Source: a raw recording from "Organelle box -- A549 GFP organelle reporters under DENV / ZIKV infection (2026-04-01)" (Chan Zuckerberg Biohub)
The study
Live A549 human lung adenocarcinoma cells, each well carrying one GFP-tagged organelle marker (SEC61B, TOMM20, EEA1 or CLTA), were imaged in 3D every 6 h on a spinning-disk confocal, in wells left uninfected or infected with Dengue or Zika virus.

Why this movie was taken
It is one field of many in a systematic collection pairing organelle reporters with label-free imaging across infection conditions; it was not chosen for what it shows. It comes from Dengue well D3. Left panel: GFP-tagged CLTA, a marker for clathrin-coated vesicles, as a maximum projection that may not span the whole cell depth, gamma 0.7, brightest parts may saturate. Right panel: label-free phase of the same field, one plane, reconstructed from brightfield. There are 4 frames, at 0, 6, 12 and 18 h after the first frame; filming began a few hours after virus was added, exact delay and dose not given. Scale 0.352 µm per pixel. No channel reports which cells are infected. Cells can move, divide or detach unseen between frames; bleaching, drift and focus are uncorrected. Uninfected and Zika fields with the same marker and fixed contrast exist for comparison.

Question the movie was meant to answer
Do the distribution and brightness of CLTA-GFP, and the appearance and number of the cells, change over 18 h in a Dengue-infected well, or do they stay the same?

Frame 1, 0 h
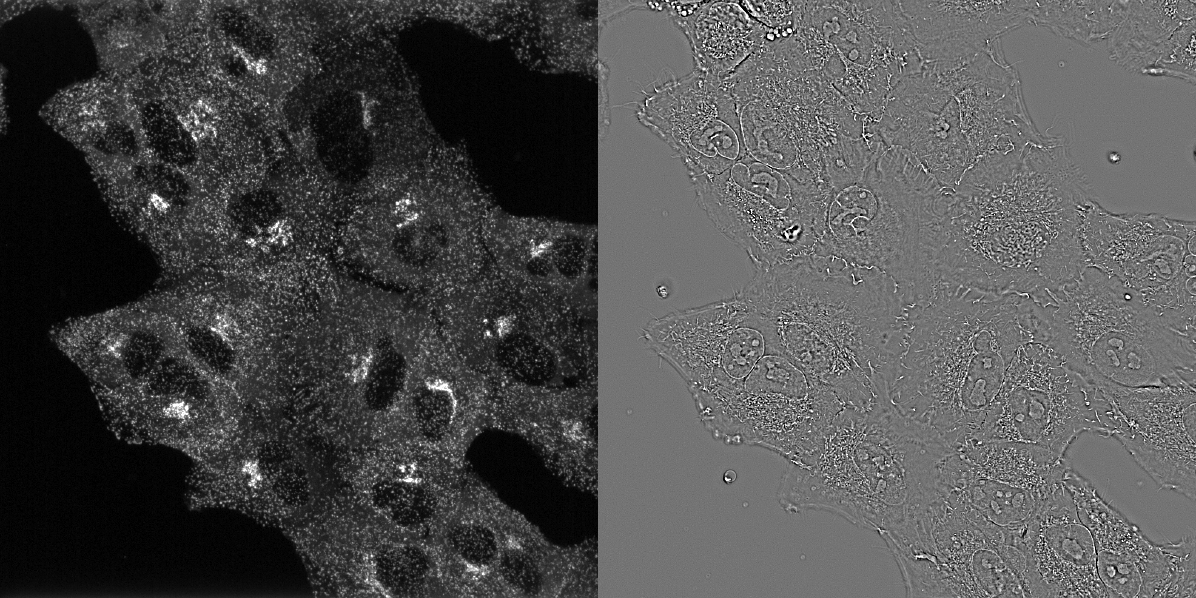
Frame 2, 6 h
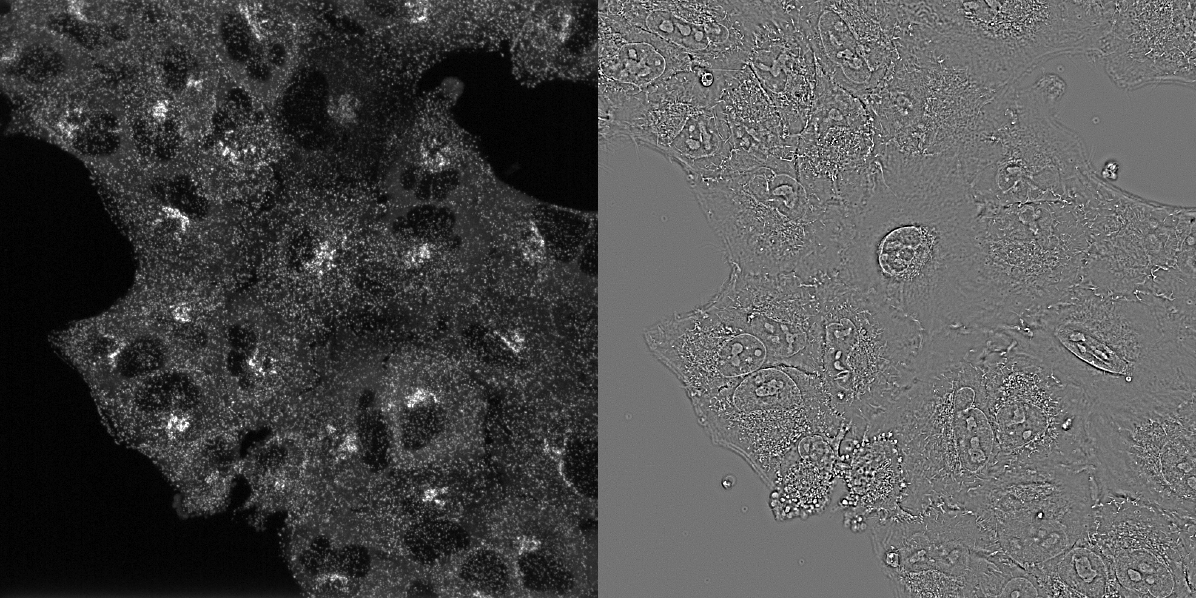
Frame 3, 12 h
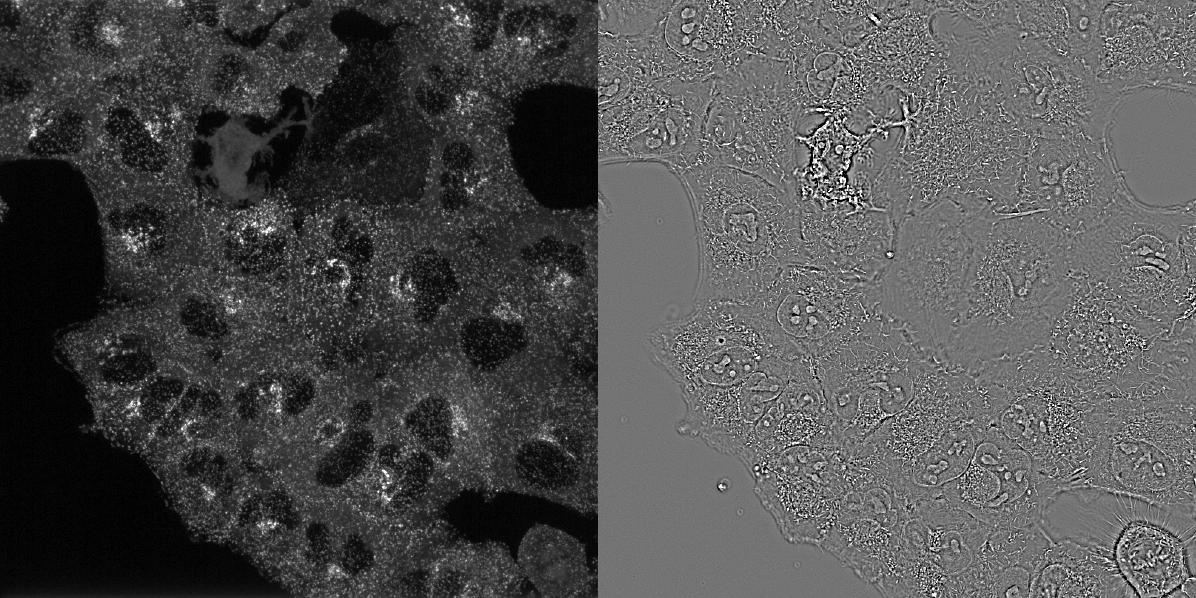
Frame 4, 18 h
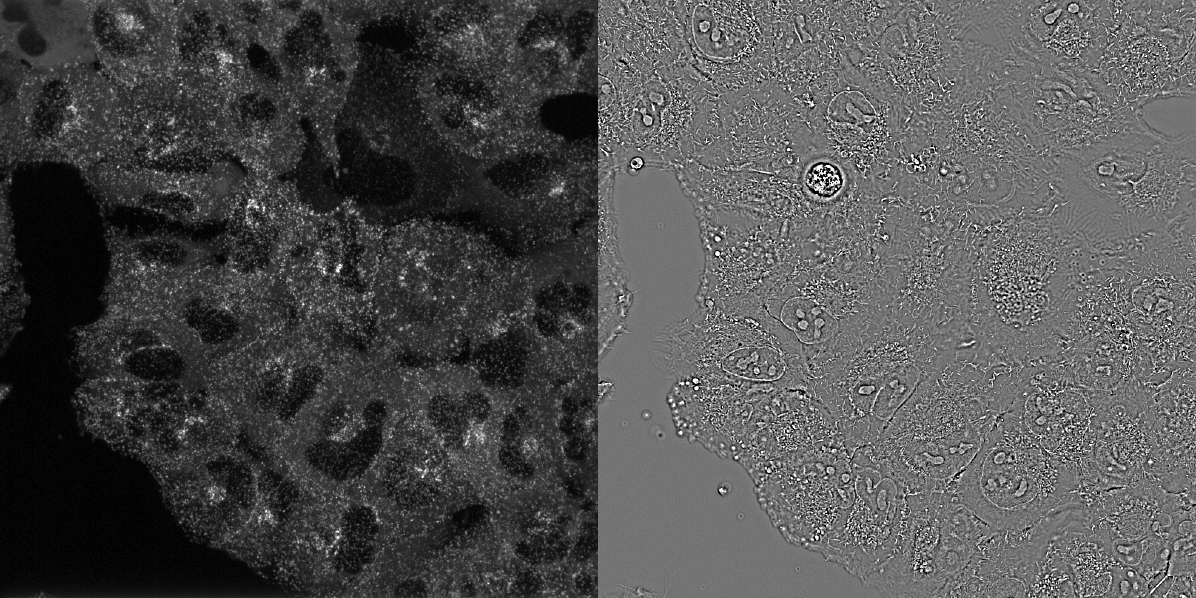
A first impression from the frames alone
The perinuclear clathrin pool declines while surface-type puncta stay dense. The frames show bright, compact clusters beside most nuclei at 0 and 6 h, and mostly small, loose or faint ones at 12 and 18 h, while puncta still fill the same cells. The earlier measurement gave 1.6% of cell area in clusters at 0 h and 0.3% at 18 h, against 0.8 to 1.1% in three uninfected fields at the end. Bleaching or defocus should also dim the puncta, and these lost contrast about as in uninfected fields. From established knowledge, AP-1 and GGA adaptors recruit clathrin at the trans-Golgi and AP-2 at the plasma membrane, so one pool could change alone. It is inference that the virus removes the Golgi adaptors or Arf1 activity, or scatters the Golgi itself; growing cell density is another explanation.

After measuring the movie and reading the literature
Dengue wells lose clathrin beside the nucleus
In 3 of 3 fields of dengue-treated lung cells, the bright clump of clathrin beside the nucleus faded over 18 hours by about a quarter to a third relative to the clathrin dots elsewhere, against 5% or less in 2 of 2 uninfected fields, but some other measures also fell in the uninfected fields and the cause was not tested.

What could not be tested comes first: no marker shows which cells are infected, none shows the Golgi or its adaptors, and the projection may not span the cells. Cause and mechanism are therefore inferred.

Clathrin is recruited at the surface by AP-2 and at the trans-Golgi and endosomes by AP-1 and GGA (established knowledge). CLTA-GFP shows scattered puncta and a compact cluster beside the nucleus, presumably the two pools.

In the Dengue field the clusters are bright at 0 h and small, loose and faint at 18 h. Cluster intensity relative to puncta contrast falls from 9.3 to 6.1. Puncta keep their density but dim by 21%, as in uninfected fields. The ratio falls in 3 of 3 Dengue fields from two wells (0.65, 0.74, 0.69 of start), less in the one Zika field (0.78), and hardly in 2 of 2 uninfected fields (0.96, 0.95). The order of Dengue below uninfected holds in all 12 variants of the measure. Some single-field intervals overlap.

Simulated dimming and blur do not reproduce the fall, and sharpness is kept. Dimming only the clusters by 30% in uninfected frames does, giving 6.4-6.6.

Other measures are less specific. Bright clusters per detected nucleus drop in uninfected fields too (16/20 to 17/42; 17/26 to 21/54), and 2 of 3 Dengue fields do not drop proportionally more than the first of these; in absolute number, bright clusters fall only in the Dengue and Zika fields. One Dengue field is close to uninfected in cluster area and signal share. In the most crowded areas one uninfected field fell as steeply as Dengue, though from few such areas. Yet the other uninfected field is as crowded as the main one and keeps its clusters, and at 18 h Dengue is lower in crowded and sparse areas alike.

My reading is that clusters fade somewhat with time in every well and more in Dengue wells, with infection the likely cause of the excess (about 60%). A Golgi lifted beyond the projected depth is not excluded; puncta over nuclei, unchanged relative to cytoplasm in the Dengue fields, give only weak evidence against it.

The nearest paper opened reports dispersal of cis-Golgi GM130 in Dengue and Zika infection at 48 h in other cells. AP-1A near Dengue dsRNA and CLINT1 binding NS3 keep adaptor withdrawal possible. New here is only the live clathrin view, with no report of it found in ten searches. The deciding experiment is GM130, TGN46, AP-1 and viral antigen in full-depth stacks, cell by cell.

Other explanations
1. Crowding or time in culture (about 15% as the whole cause). For: cluster measures per nucleus fall in 6 of 6 fields; in the per-nucleus fit, time absorbs part of the Dengue deficit; in areas over 97% covered, uninfected D1 falls from 10.9 to 7.9 (0.72), like Dengue (7.9 to 6.1, 8.9 to 5.8, 8.2 to 5.8), though few such areas exist in D1 (8-20% of the field). Those areas also start lower in Dengue than in uninfected fields. Against: uninfected D2, as crowded as the main field at 18 h (54 detected nuclei, 0.88 coverage), keeps 9.3, and 9.6 in its fullest areas; at 18 h Dengue is lower both in full areas (5.8-6.1 against 7.9 and 9.6) and sparse ones (5.7-6.8 against 8.8 and 9.4).

2. Golgi lifted beyond the projected depth in taller or rounder cells (about 15%). Not excluded: the projection may not span the cell, and only stacks can tell. Weak evidence against: puncta contrast over nuclei relative to cytoplasm did not fall in the Dengue fields (about 0.55 to 0.56, 0.57 to 0.58, 0.50 to 0.55), so there is no sign that the imaged range changed.

3. Well or position effect (about 10%). D1-D6 are in order by condition. Starting indices agree, but per-nucleus peak in Dengue D4 was already low at 0 h (47.8 against 71-88).

4. Bleaching, defocus or clipping (under 5%). Simulations and sharpness speak against it.

Mechanism, given a real effect: Golgi dispersal about 60%, selective loss of AP-1/GGA or Arf1 with an intact Golgi about 25%, other about 15%. None tested.

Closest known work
Nearest: PMC8648732 (opened). Dengue and Zika, MOI 3, fixed at 48 hpi, turn compact juxtanuclear GM130 into a dispersed pattern in Vero, BHK-21 and C6/36 cells; NS1 expression alone does so at 24 h. Same: the compact Golgi-region signal loosens with both viruses. Different: cis-Golgi marker, fixed cells, other cell types; the passages read do not mention clathrin. What is left as new: following the clathrin pool in living A549 cells over 18 h, with peripheral puncta as an internal reference.

PMC4474434 (opened in passages): AP-1A supports Dengue RNA replication in Huh7 and partly colocalises with dsRNA near the nucleus; no clathrin pool measured over time in the passages read.

PMC9133654 (opened in passages): CLINT1, which binds clathrin and AP-1, binds Dengue NS3 when phosphorylated and promotes assembly and egress; no loss of Golgi clathrin in the passages read.

Not opened, abstracts only: PMC8435300, Golgi barely visible in Zika-infected glioblastoma cells; PMC7925091, hepatitis C virus fragments the Golgi.

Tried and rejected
Dark-hole nuclear segmentation merges, splits and invents nuclei, so per-nucleus results are rough; they show a decline in uninfected fields too. In the density regression, fitted on only two uninfected fields, Dengue D4 is already low at 0 h and time absorbs about a third to nearly half of the Dengue deficit at 18 h. A relative-area measure (clRel) separates the conditions poorly. Low-threshold peak counts do not fall: clusters weaken rather than vanish. Phase sharpness was uninformative. I withdrew the claim that break-up is specific to Dengue, because piece numbers rise in every field. Four listed movies could not be opened within the limit.

